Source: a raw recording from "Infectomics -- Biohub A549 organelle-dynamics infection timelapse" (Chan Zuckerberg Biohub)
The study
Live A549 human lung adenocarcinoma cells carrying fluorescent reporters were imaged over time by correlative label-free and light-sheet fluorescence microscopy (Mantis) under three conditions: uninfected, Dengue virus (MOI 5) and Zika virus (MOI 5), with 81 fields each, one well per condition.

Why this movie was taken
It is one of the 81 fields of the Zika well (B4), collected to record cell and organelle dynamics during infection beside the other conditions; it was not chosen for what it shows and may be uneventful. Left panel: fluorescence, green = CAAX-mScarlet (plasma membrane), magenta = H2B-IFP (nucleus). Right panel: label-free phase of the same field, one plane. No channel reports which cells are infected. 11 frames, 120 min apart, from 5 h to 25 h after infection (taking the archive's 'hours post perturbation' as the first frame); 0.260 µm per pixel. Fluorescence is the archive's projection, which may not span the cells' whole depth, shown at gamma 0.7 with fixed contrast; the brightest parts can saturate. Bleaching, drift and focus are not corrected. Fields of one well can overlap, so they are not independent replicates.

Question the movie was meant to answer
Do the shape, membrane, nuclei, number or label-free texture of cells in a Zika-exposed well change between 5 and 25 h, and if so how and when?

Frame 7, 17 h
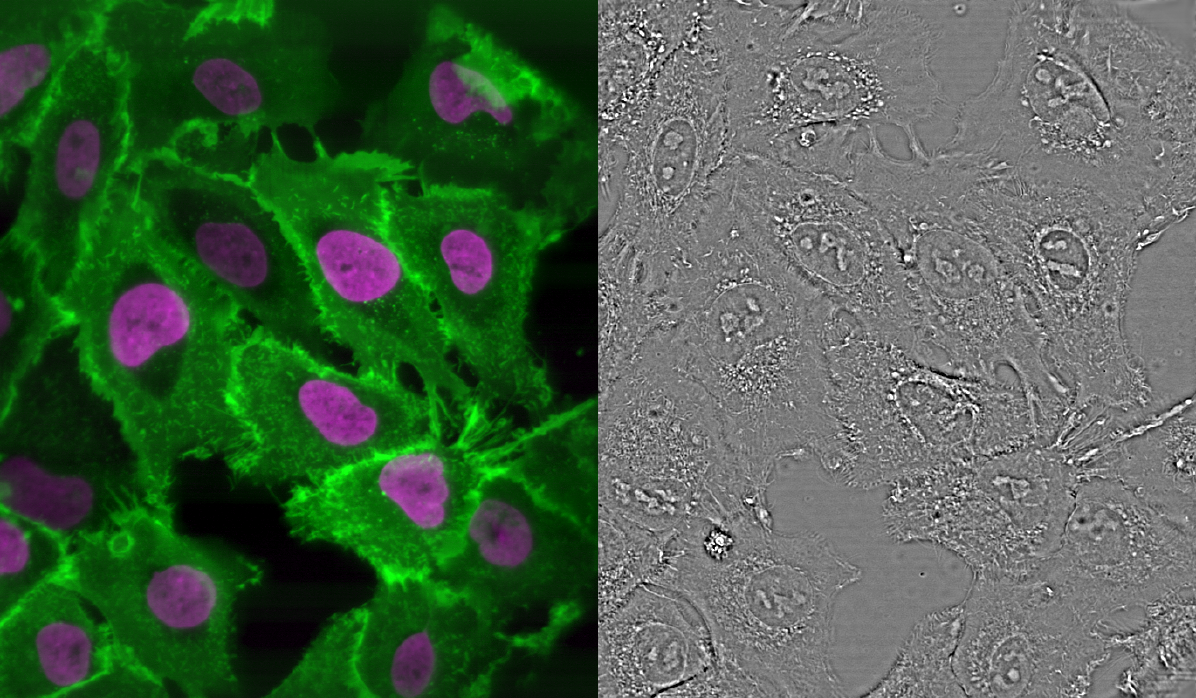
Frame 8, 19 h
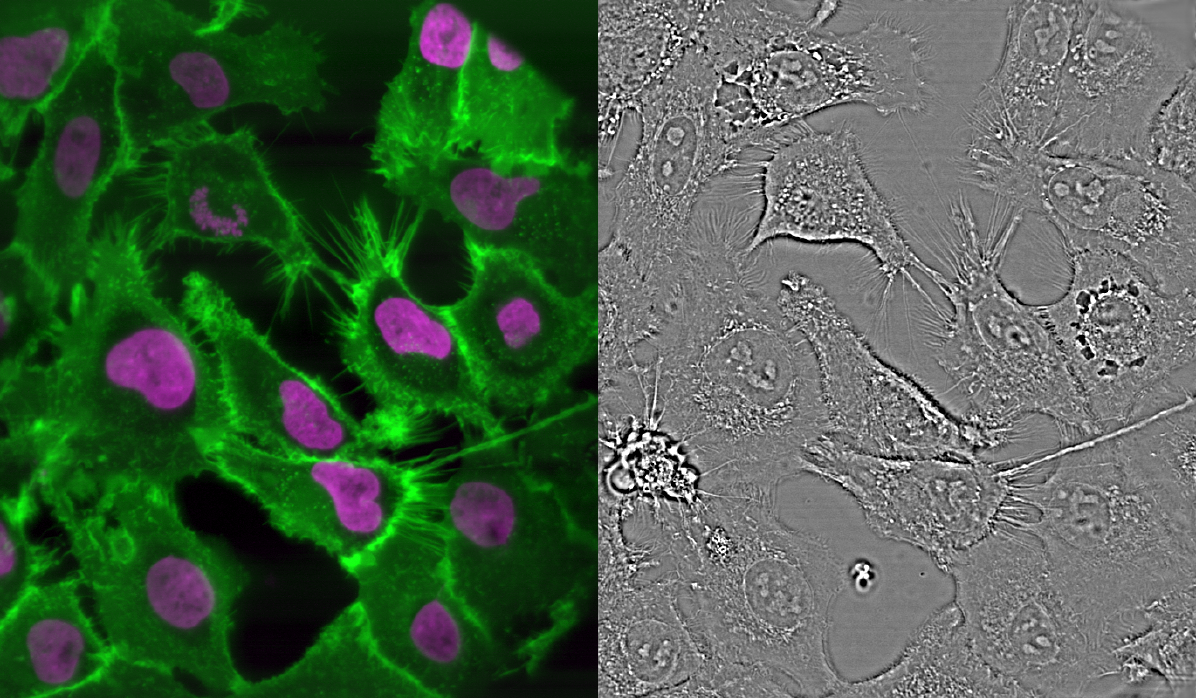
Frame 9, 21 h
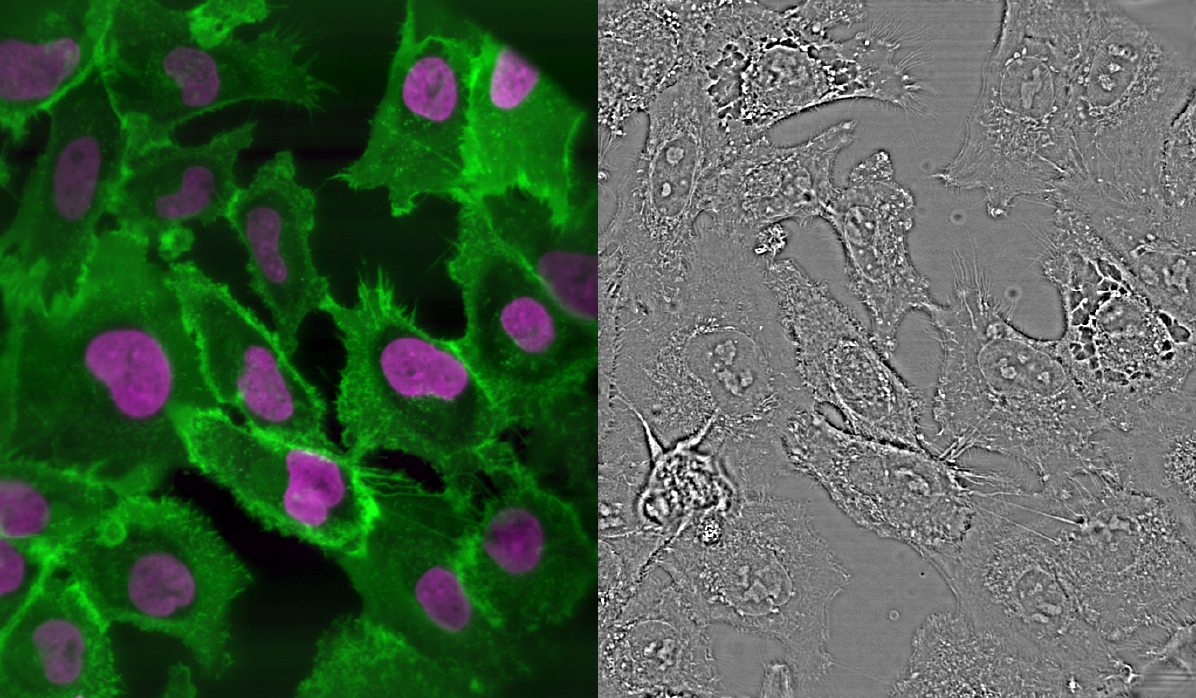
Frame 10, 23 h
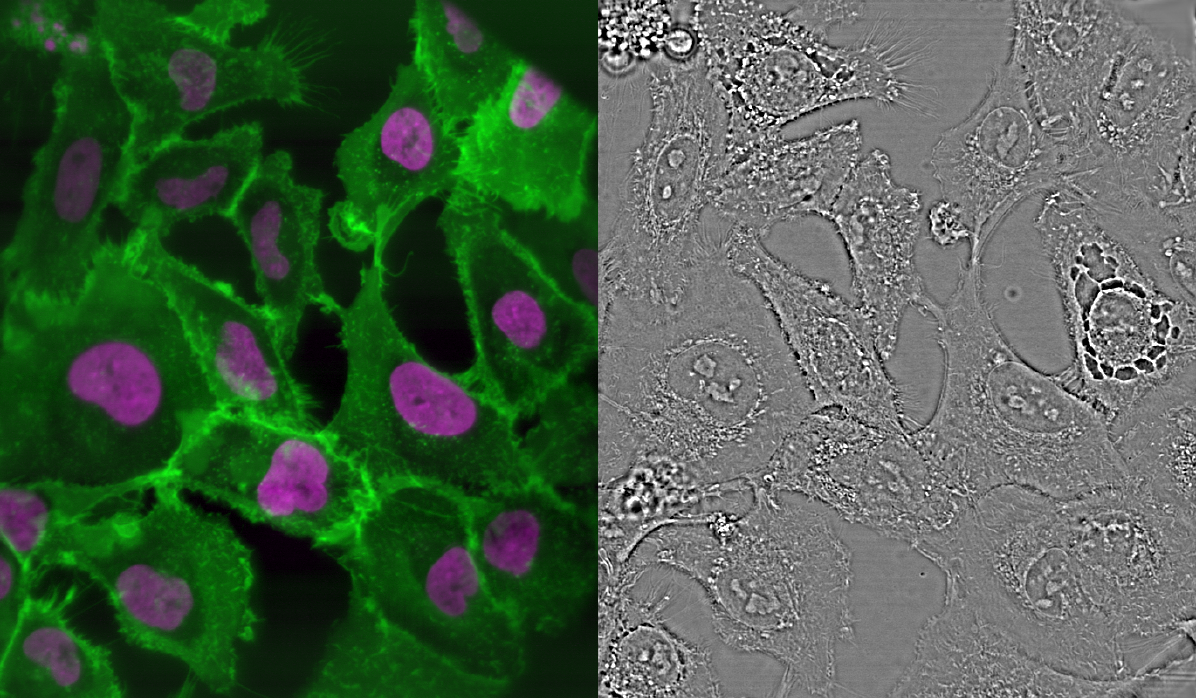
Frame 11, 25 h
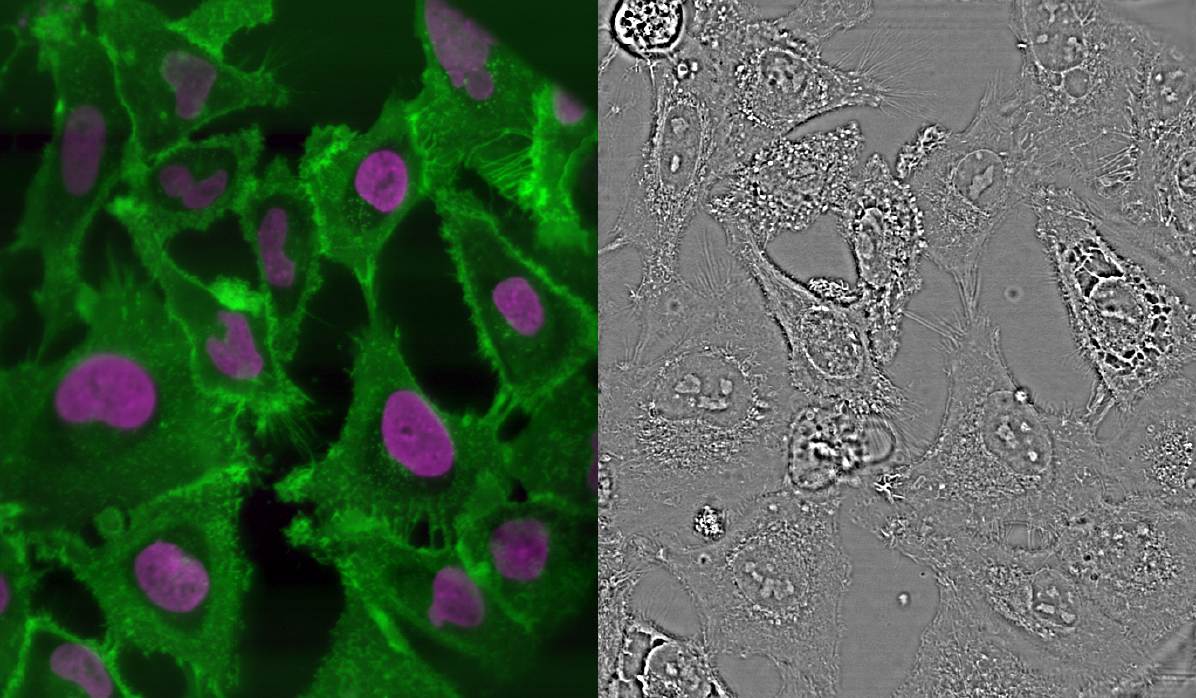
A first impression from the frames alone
A persistent ring of perinuclear compartments in one cell, while a neighbour's disperse. Seen: between 17 and 19 h dense bodies gather around the nuclei of the polygonal and top cells. The polygonal cell's become larger and smoother by 23 h and persist at 25 h around an intact nucleus, while the cell respreads and stays attached. The top cell's have largely gone by 25 h in this phase plane, and similar compartments appear in a lower-left cell late. CAAX does not outline them. Known: Zika can produce ER-derived vacuoles in other cell types. Inference: this may be a stress state that cells can either sustain or leave, rather than an obligatory step to death. The three confirmed or suspected deaths here are in other cells, so vacuolation and death may be separate outcomes. No marker shows infection.

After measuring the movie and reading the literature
Watery vacuoles around nuclei, with differing fates
In virus-exposed wells, 6 lung cells were seen to form pale, watery vacuoles around the nucleus; of the 4 that could be followed for at least one later frame, 1 kept them, 2 lost them from the single imaged plane while still alive, and 1 probably died.

What could not be tested comes first: no ER, lysosome or infection marker, no phase z-stack, 2 h intervals, one well per condition. Cause, vacuole origin and true resolution are inference.

Seen: the polygonal cell is ordinary at 17 h, ringed by dark compartments at 19 h, foam-like at 21-23 h and still so at 25 h, spread and with an intact nucleus. Dark area in hand boxes goes 37.9, 89, 153, 177, 157 um2, although median compartment size does not grow after 19 h. The top cell reaches 131 um2 at 21 h and falls to 63 at 25 h, when large compartments are gone by eye. A lower-left cell gains them by 25 h. The first reader's 'dense bodies' is wrong: nucleoli are bright and these are dark, so they are fluid-like vacuoles, not lipid droplets.

Across six movies I counted 6 such cells: 3 here, 1 in Zika field 007008, 2 in the Dengue field; none by eye in Zika field 003004 or in two uninfected fields. Four could be followed: 1 kept its vacuoles, 2 lost them from the plane while attached, 1 probably died. The clearest loss is a Dengue cell, with a tubular network at 21 h, filled at 23 h, network back at 25 h. Against a true loss, its nuclear box sharpness jumps at 23 h (213, 679, 211) and the area change sits on debris (86.8, 145.9, 42.0 um2); the top cell's local sharpness falls at 25 h while the whole field's does not.

'Vacuolation and death may be separate' is not upheld as stated. The 007008 cell was vacuolated at 19-21 h and rounded with a condensed nucleus at 23 h. Two dying cells here showed no ring one frame before, but a short episode could be missed. 'Persist or leave' does fit 3 of 4 followable cells.

Best explanation: virus-linked, perhaps ER-type vacuolation, not specific to Zika, about 60%. Endosomal or macropinocytic origin remains possible, since lack of a CAAX rim in a projection is weak evidence. The control is weak too: a detector reached 20 objects in one uninfected frame that I did not inspect.

Zika-induced ER-derived vacuoles ending in paraptosis-like death are known; the nearest text I opened is the review PMC6971992, and the original could not be opened. The record has no paper. This is a new case of a known kind; only reversal in single cells, n = 2 in one plane, might be new. Single-plane imaging could have produced the apparent disappearance, not the vacuoles themselves.

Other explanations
1. Endosomal, lysosomal or macropinosome vacuoles: about 20%. For: lucent; vacuolation of this kind is described in drug-treated A549 (PMC9267113, abstract only). Against: no CAAX rim, which is weak evidence because the projection may not span the cell.
2. Swollen mitochondria: about 5%. The Dengue cell's tubular network is back at 25 h.
3. Lipid droplets: under 3%; they would be bright like nucleoli.
4. Plane change explains the disappearance: about 30% for the top cell, 25% for Dengue cell A (sharpness jump at 23 h). It does not explain the vacuoles themselves, which have walls and repeat over four frames in the polygonal cell.
5. Phototoxicity, culture stress or a well effect: about 15%. Against: none seen in 2 uninfected fields. For: one well per condition, and Dengue cell A lies under debris.
6. Infected or bystander cell: cannot be judged.

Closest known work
Nearest opened: PMC6971992 (review, passages read): time-lapse and EM work showed extensive ER-derived vacuoles in Zika-infected cells that eventually ended in paraptosis-like death. Same: perinuclear vacuoles in virus-exposed living cells. Different: here A549, and 3 of 4 followable cells were still attached at the end.
PMC7508361 (passages read): Zika-infected myoblasts, vacuolation and ER changes at 48 h, caspase-independent; other cell type, not followed singly.
PMC9555206 (passages read): Zika vacuoles in neural progenitors, reduced by heparin; names HeLa, fibroblasts and astrocytes as earlier cases.
PMC9640912 (passages read): live ER reporter in Dengue-infected U2OS; ER signal rises; no vacuole reversal in the passages read.
PMC9267113 (abstract only): methuosis vacuoles in drug-treated A549.
Monel et al. 2017, PMC5470047: the original report; could not be opened, may already contain reversal.
Left as possibly new: disappearance of vacuoles in single attached cells, n = 2, one plane.

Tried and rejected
Blob detectors missed obvious vacuolated cells, so their negatives were discarded. A looser one found the polygonal cell (24-25 objects within 60 px at 23-25 h) and Dengue cell A (25), but fired on dead cells and debris (up to 33) and reached 20 in uninfected field 007004 at 13 h, a frame and place I did not inspect; this goes against a clean control and no rate is claimed. Dense or lipid bodies: rejected from contrast. Global focus loss at 25 h: rejected. 'Vacuolation and death are separate': not upheld.
Artefact check: the phase panel is one plane of a high-passed reconstruction. Filtering can exaggerate dark/bright edges, and the single plane can hide vacuoles, but neither would create walled, perinuclear compartments in one cell over four frames beside normal cells. The fluorescence projection could hide a thin CAAX rim. Phase saturation rose from 0.2-0.5% to 1.0-1.4% from 19 h, with dead cells in the field. The field itself was not chosen for the event, but the cell was picked by the first reader.

